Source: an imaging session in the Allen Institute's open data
# Layer 1 fades as the sprints go on: inhibition in the visual cortex of a mouse that quit its task

For 35 minutes this mouse sat or strolled, watched flashing stripes and licked for water when they turned. Then it gave up and spent the rest of the hour in bursts of sprinting. Throughout, a microscope followed 418 inhibitory neurons in one column of its primary visual cortex.

Running is known to excite such neurons, and the first sprints drove them hard. But within minutes most cells in layer 1, just under the surface of the brain, were less active in a sprint than they had been during a walk at one sixth of the speed. Their signal that the stripes had turned, meanwhile, carried on after the mouse stopped using it. And when the flashing finally ceased, about a third of the upper cells surged and stayed high.

## The circuit and the experiment

Other work has sorted cortical inhibitory neurons into a few families. Parvalbumin cells inhibit the cell bodies of excitatory neurons. Somatostatin cells inhibit their dendrites. VIP cells mainly inhibit other inhibitory cells. Layer 1 holds further types, many marked by the gene Ndnf, which sit among long-range inputs from the rest of the brain and deliver slow inhibition to the tips of excitatory dendrites (Abs et al., 2018, in auditory cortex).

In this 16-week-old male, inhibitory neurons of all families made the calcium indicator jGCaMP8s. The families cannot be told apart here, so any cell type named below is a guess from depth and behaviour. Eight planes, each 400 µm wide and lying 40 to 302 µm deep, were imaged about eleven times a second. I call the 108 cells at 40 and 76 µm "layer 1" and the 176 cells at 244 to 302 µm "deep", although they reach only to about the bottom of layer 2/3. Activity is given as ΔF/F, the percentage by which a cell's fluorescence exceeds its baseline. The pupil and gaze were not available.

The mouse was at an early stage of learning a change-detection task. A stationary grating appeared for a quarter of a second, every three quarters of a second. Now and then it turned by 90 degrees, and a prompt lick earned water. While it worked, the mouse caught 73 of 90 changes, typically in 0.41 s. It was impulsive, licking at about one repeat in five and so cutting short 79% of trials. After about 0.75 ml of water it quit, and caught only 5 of the next 97, although the lick sensor still registered many contacts, mostly in mid-sprint and perhaps accidental. It covered 75 m on its running disc before quitting and 297 m afterwards.

## Movement recruits nearly every cell, but not at one pace

The largest signal in this patch of visual cortex was the animal's own movement. Of the 418 cells, 375 were reliably more active during locomotion and only five were less active. One shared fluctuation made up 43% of the variance across cells, and average activity followed speed with a rank correlation of 0.65.

Repeated gratings did far less. They excited two thirds of the cells, but the average flash added only 1.4% ΔF/F in layer 1 and 3.8% in the deep cells. Walking added about 38% and 23%.

The two depths also kept different time. When a walk began, deep cells reached nine tenths of their plateau in about 1 s. Layer 1 cells took about 2.6 s.

Broad recruitment agrees with earlier findings that running excites parvalbumin, somatostatin and VIP cells alike during visual stimulation (Pakan et al., 2016). Acetylcholine is a likely contributor, since the inhibitory types most active in arousal favour excitatory receptors for it (Bugeon et al., 2022). The slow climb in layer 1 would suit such a modulator, though slower calcium handling in those cells could also produce it.

## Layer 1 answers the first sprints, then fades

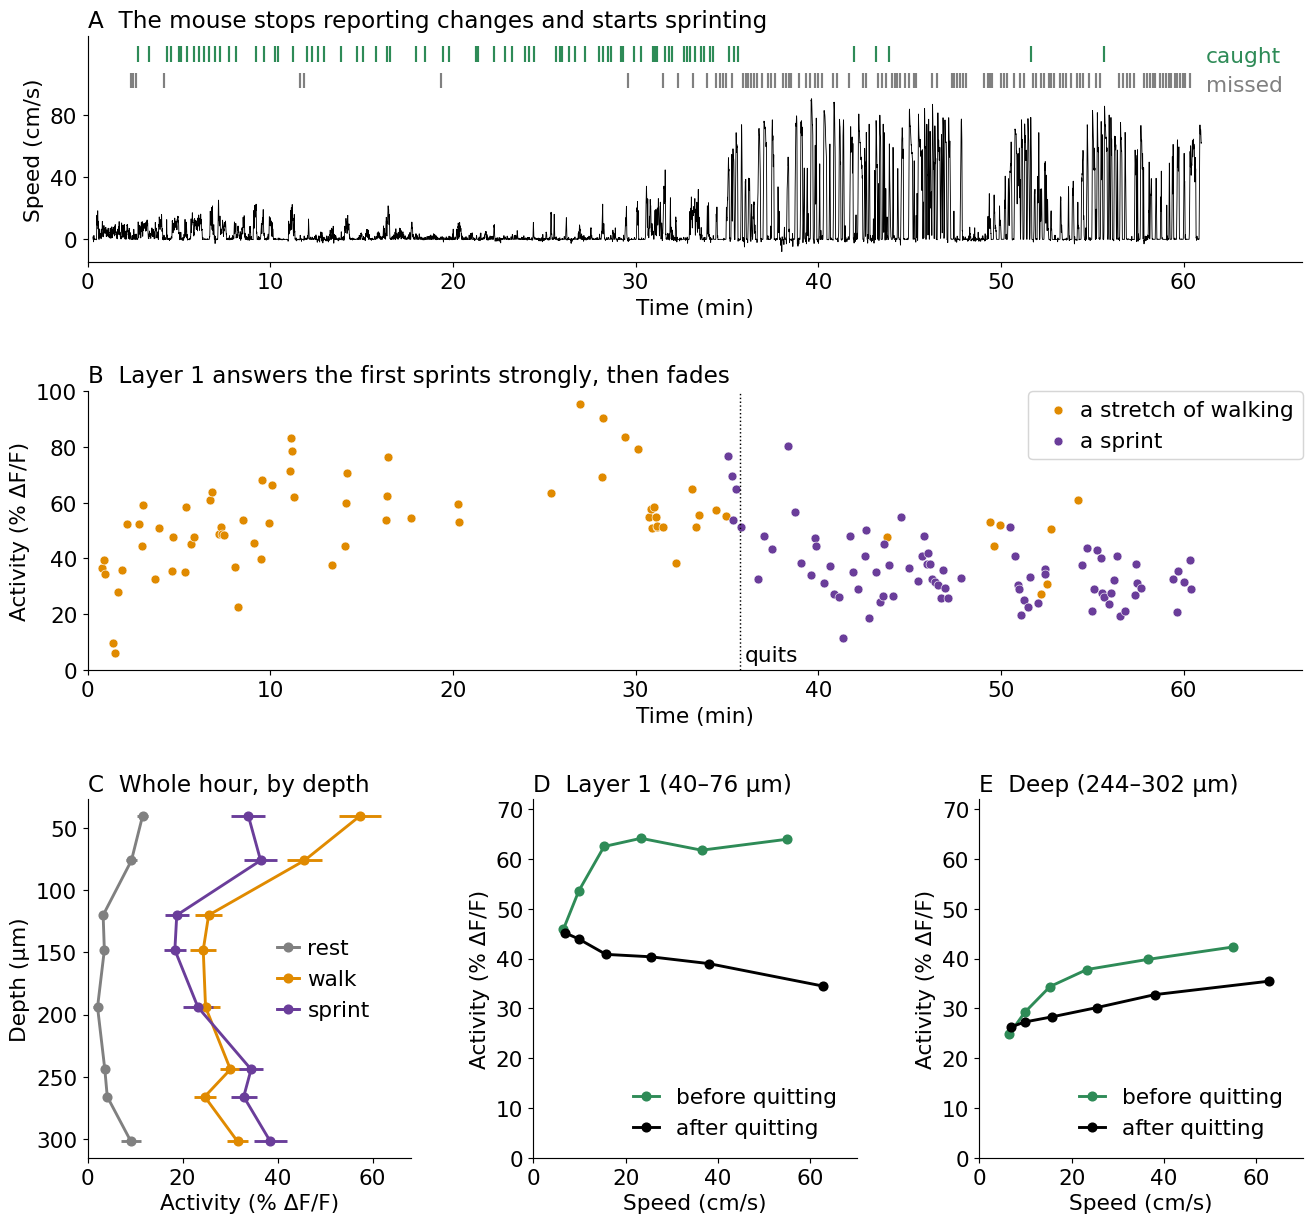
Over the whole hour, layer 1 cells averaged 11% ΔF/F at rest, 49% during walking at about 10 cm/s, and only 34% during sprints at about 63 cm/s. Deep cells went from 6% to 29% to 35% (panel C). Walking beat sprinting in 79% of layer 1 cells and in 32% of deep cells.

This was no fixed preference for slowness. Until the mouse quit, layer 1 activity rose with speed and levelled off above about 15 cm/s (panel D). The first five sprints, all within a minute, drove it to 62%, no less than the walks of the preceding five minutes (54%). From about four minutes later, similar sprints gave only 33% (panel B). Deep cells slipped far less, from 42% to 34%, and their activity rose with speed both before and after quitting (panel E).

After quitting, the mouse still mixed slow runs with fast ones, and two things predicted a weak layer 1 response about equally well. Across 71 of these late runs, the response was smaller the faster the run (rank correlation −0.47) and the more the mouse had run in the preceding minute (−0.46). Each relation held after allowing for the other and for elapsed time. At 40 µm, two thirds of the cells individually declined with speed. Deep cells were indifferent to recent running and modestly favoured the faster runs (0.33).

Fading fluorescence and a few micrometres of drift in focus cannot be the whole explanation, because layer 1 still reached about 50% on the slowest late runs. But the gap between walking and sprinting is firm only at the top. It persisted in layer 1 without any correction for the glow of surrounding fibres, the neuropil, whereas at 120 to 148 µm it largely depended on that correction. And since quitting and sprinting began together, their effects cannot be fully separated.

Two mechanisms seem plausible, and both are guesses. Layer 1 may follow an alertness that accompanies occasional movement and wanes once dashing becomes repetitive. Or repeated sprinting may recruit cells that inhibit layer 1. Somatostatin cells are candidates, because running strengthens their responses to large stimuli (Dipoppa et al., 2018) and they control the responses of Ndnf cells (Abs et al., 2018). Either way, the same speed can set a different balance between shallow and deep inhibition, which the single label "running" would hide.

## When the flashes stop, a third of the upper cells surge

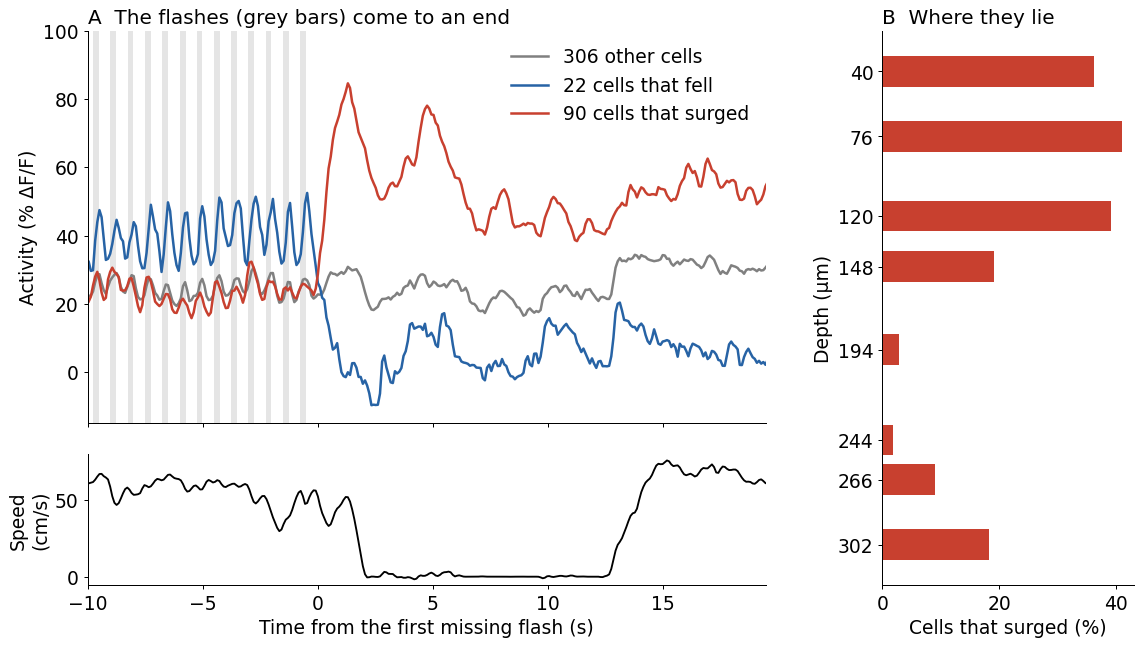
The session held 4,796 flashes with none omitted. The last came while the mouse was sprinting, and imaging continued for 20 s. As the next flash fell due and failed to appear, 90 cells climbed from an average of 25% ΔF/F to a peak of 85%, reached 1.35 s later. They included 71 of the 206 cells above 150 µm and only 19 of the 212 below. Forty-one cells reached a higher level in those last 20 s than at any moment of the task.

This happened once, so it needs comparisons. At 207 other moments of sustained running, typically one cell rose as sharply, and never more than 17. The mouse halted two seconds into the gap, but the same cells barely changed ahead of 49 other halts. Nor was the surge only a brief startle. When the mouse sprinted again, 15 to 20 s after the flashes ended, these cells stood at 55%, twice their level during the preceding sprint.

A smaller, mostly deeper group of 22 cells did the opposite. They had pulsed strongly with each flash, and now fell from 41% to 5%, where they stayed even during the renewed sprint. The start of the session showed the mirror image. When the flashes first began, 66 of the 90 surging cells dropped and 19 of the 22 falling cells rose, although the mouse also slowed at that moment.

The surge had been foreshadowed all hour. During running, though not at rest, the surging cells crept upward by about 2% in the last quarter second before each flash, and the flash then halted the climb. Among the upper cells, the steeper this small ramp, the larger the final surge (rank correlation 0.57).

VIP cells in mice trained on natural images behave this way, ramping between familiar pictures and further when one is omitted (Garrett et al., 2020). This session shows a similar pattern at the earlier, grating stage of training. It need not mean that the cells predict the flash. Electrical recordings in this task find ramps that simply run on through an omission (Nitzan and Buzsáki, 2025). Perhaps movement pushes these cells up while flash-driven inhibitory cells push them down, and the end of the flashes removes the brake. Release alone seems insufficient, however. The cells held about 50% while the mouse sat still after the last flash, against 13% while it sat still before the first, so arousal at the sudden ending may add to the surge.

It is tempting to equate the surging cells with those that weakened in sprints, but the two sets overlapped no more than chance. Of 56 upper cells that lost over half their walking response in sprints, 16 surged. The upper layers appear to hold at least two separable kinds of modulation.

## The change signal outlasts the mouse's interest

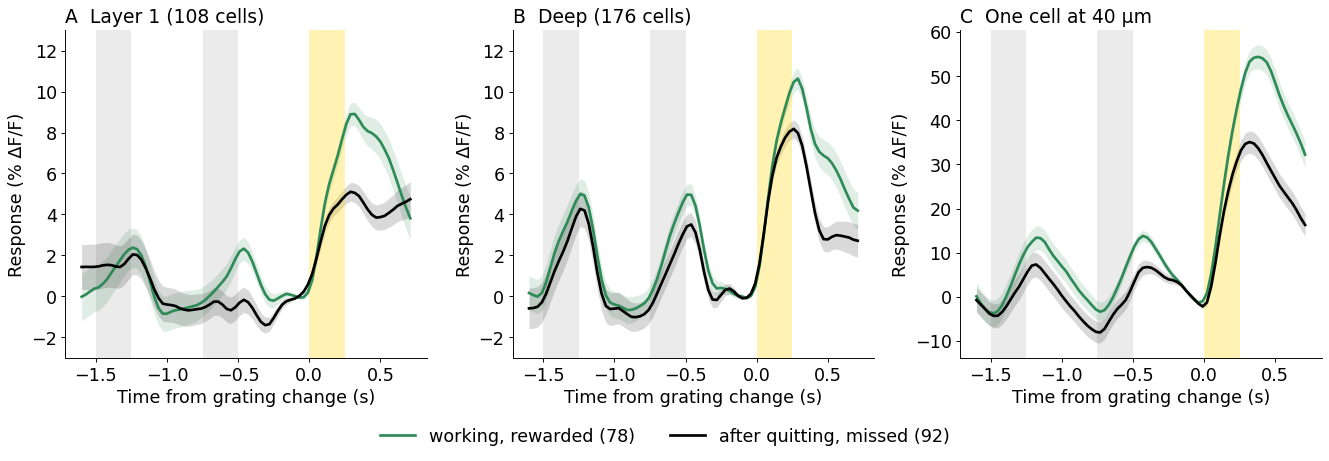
A turned grating (yellow in the figure) drove the population almost three times as strongly as a repeated one (grey), 5.4% against 1.9% ΔF/F within the first quarter second. Of the 418 cells, 198 reliably preferred the change and one preferred the repeat. Layer 1 barely answered the preceding repeats (0.8%) but gave 4.8% to a change. Deep cells added the same amount to a larger base, giving 3.3% and 7.3%. The most reliable detector, at 40 µm, responded with 22 to 28% whichever of the four gratings was new, and with 4% to repeats.

After quitting, responses to changes and repeats both shrank somewhat, but the early gap between them survived. The extra response to a change was 3.8% while the mouse worked and 3.3% afterwards, a difference within the noise, and largely the same cells carried it (correlation 0.76). The population pattern learned from the working period distinguished a single change from a repeat 85% of the time after quitting, against 90% on held-out trials before. Over the same interval the mouse's hit rate fell from 81% to 5%.

Engagement may still have had some effect. Comparing only changes that arrived while the mouse sat still, the extra response shrank from 4.9% to 3.5%. The later part of the response was also larger on rewarded trials (in the figure, the 73 hits and five free rewards), but by then the mouse was beginning to lick.

The likely mechanism is adaptation. Excitatory inputs tuned to the repeated orientation weaken, those tuned to the other stay fresh, and an inhibitory cell that pools both will answer any switch. That requires no motivation. The evidence was still available in primary visual cortex, so this mouse's misses probably arose downstream.

## The cells distinguish gratings of the same orientation

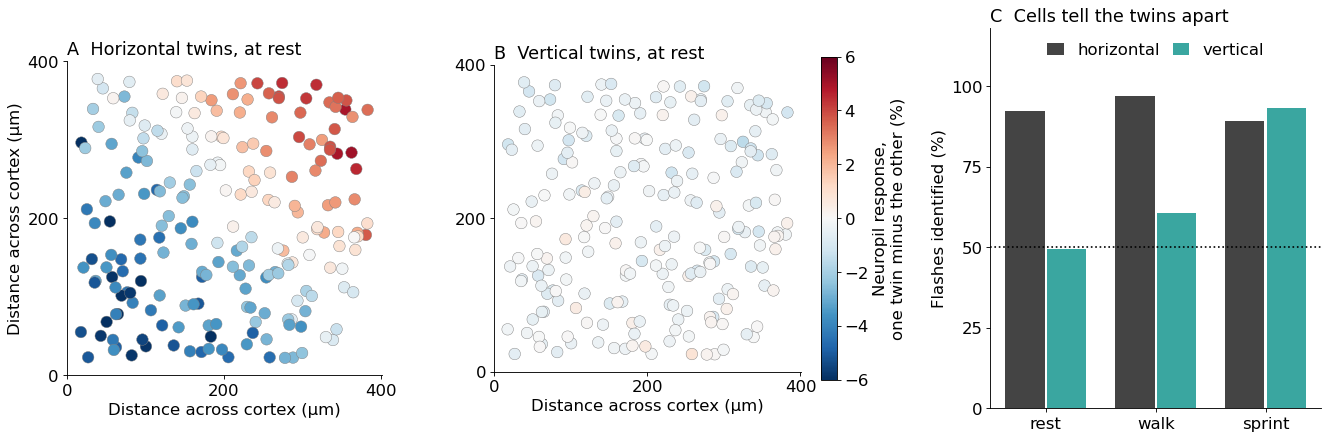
The four gratings formed two pairs of twins, each twin being the other rotated by 180 degrees. Twins share an orientation and should differ only in where their light and dark bars fall. The task never asked the mouse to tell them apart. I call the pairs horizontal and vertical following the usual convention, as the pictures themselves were not available.

The horizontal twins were far from identical to this circuit. They evoked different responses in 151 cells, about as many as distinguished horizontal from vertical (157). From a single flash, the population identified the horizontal twin 94% of the time on held-out trials, about as well as it told either twin from a given vertical grating (90%).

The neuropil suggests why. Its preference for one twin changed smoothly into a preference for the other across the 400 µm field (panel A, showing the four lower planes), in a similar direction at all eight depths. This is what the cortical map of visual space should produce if the edge of a wide bar falls across it. The cell bodies followed this gradient only weakly (correlation 0.17), and identified the twin just as well with their local neuropil signal removed. Each may sample its own scattered piece of the pattern.

The vertical twins behaved strangely. At rest the population could not tell them apart at all (49%, where chance is 50%). During walking it reached 61%, and during fast running 93% (panel C). That result held from one half of the fast running to the other. The horizontal twins stayed at 89 to 97% in every state, so this was no general sharpening of vision.

My guess is the eyes. Head-fixed mice move them mainly sideways (Meyer et al., 2020), which shifts vertical bars across the retina while leaving horizontal bars nearly in place. Sprinting may hold the gaze in one particular position. Two observations complicate this. The map for the horizontal twins also altered in fast running, which a purely sideways shift would not explain. It correlated at 0.60 with the resting map, whereas early and late resting maps correlated at 0.92. And against a simple wandering gaze, responses to vertical gratings were no more variable from flash to flash. Without eye tracking the cause remains open.

## A fruitless lick stirs most of the population

While it worked, the impulsive mouse supplied 307 isolated bouts of licking with neither a change nor a reward. They typically lasted a fifth of a second, yet were followed by a slow rise in 342 of the 418 cells, peaking at about 7% ΔF/F roughly a second after the tongue touched the spout. That is larger than the response to a repeated flash. With the disc nearly still, the rise averaged 5% over two seconds, compared with 9% after rewarded licks, which also involved a new grating and longer licking. Much of what might pass for a reward response therefore needs no reward. It may be a brief dose of the arousal that accompanies walking.

A faster signal is less believable. Starting about a quarter second before contact, some cells brightened and others dimmed in near mirror image. Cells clipped by the edge of the image, which are very sensitive to tissue movement, showed the same time course. Much of this apparent preparation to lick may be the brain shifting as the jaw opens.

## Two cells on their own schedule

One cell at 302 µm was among the very few that did not follow the crowd. It switched between a low state near 20% ΔF/F and a high state near 150%, staying mostly high for up to three and a half minutes and mostly low for up to five. It was active under all four gratings, its slow swings were almost unrelated to speed (correlation −0.09), and the surrounding neuropil showed no comparable steps. Self-sustaining firing or a slow modulatory input could explain it.

Another, at 40 µm, was the layer 1 pattern taken to an extreme. It averaged 45% at rest, 56% during walking and 9% during sprints. It went quiet for minutes when the sprinting began, including the pauses between runs, and partly revived when the mouse returned to slower runs. It seemed to follow the animal's mode of behaviour over minutes more than any single movement.

## What one session suggests

In this mouse, the extra response of inhibitory cells to a new grating was fairly stable, while the background on which it arrived was not. That background depended on depth, on present and recent movement and on the continuing presence of the stimulus. If the layer 1 cells here are the dendrite-targeting cells described elsewhere, they would restrain long-range input to excitatory neurons most during occasional bouts of movement and ease off under repeated sprinting. That is a hypothesis from one hour in one animal. Testing it needs identified cell types, a view of the eye and mice that sprint without quitting.

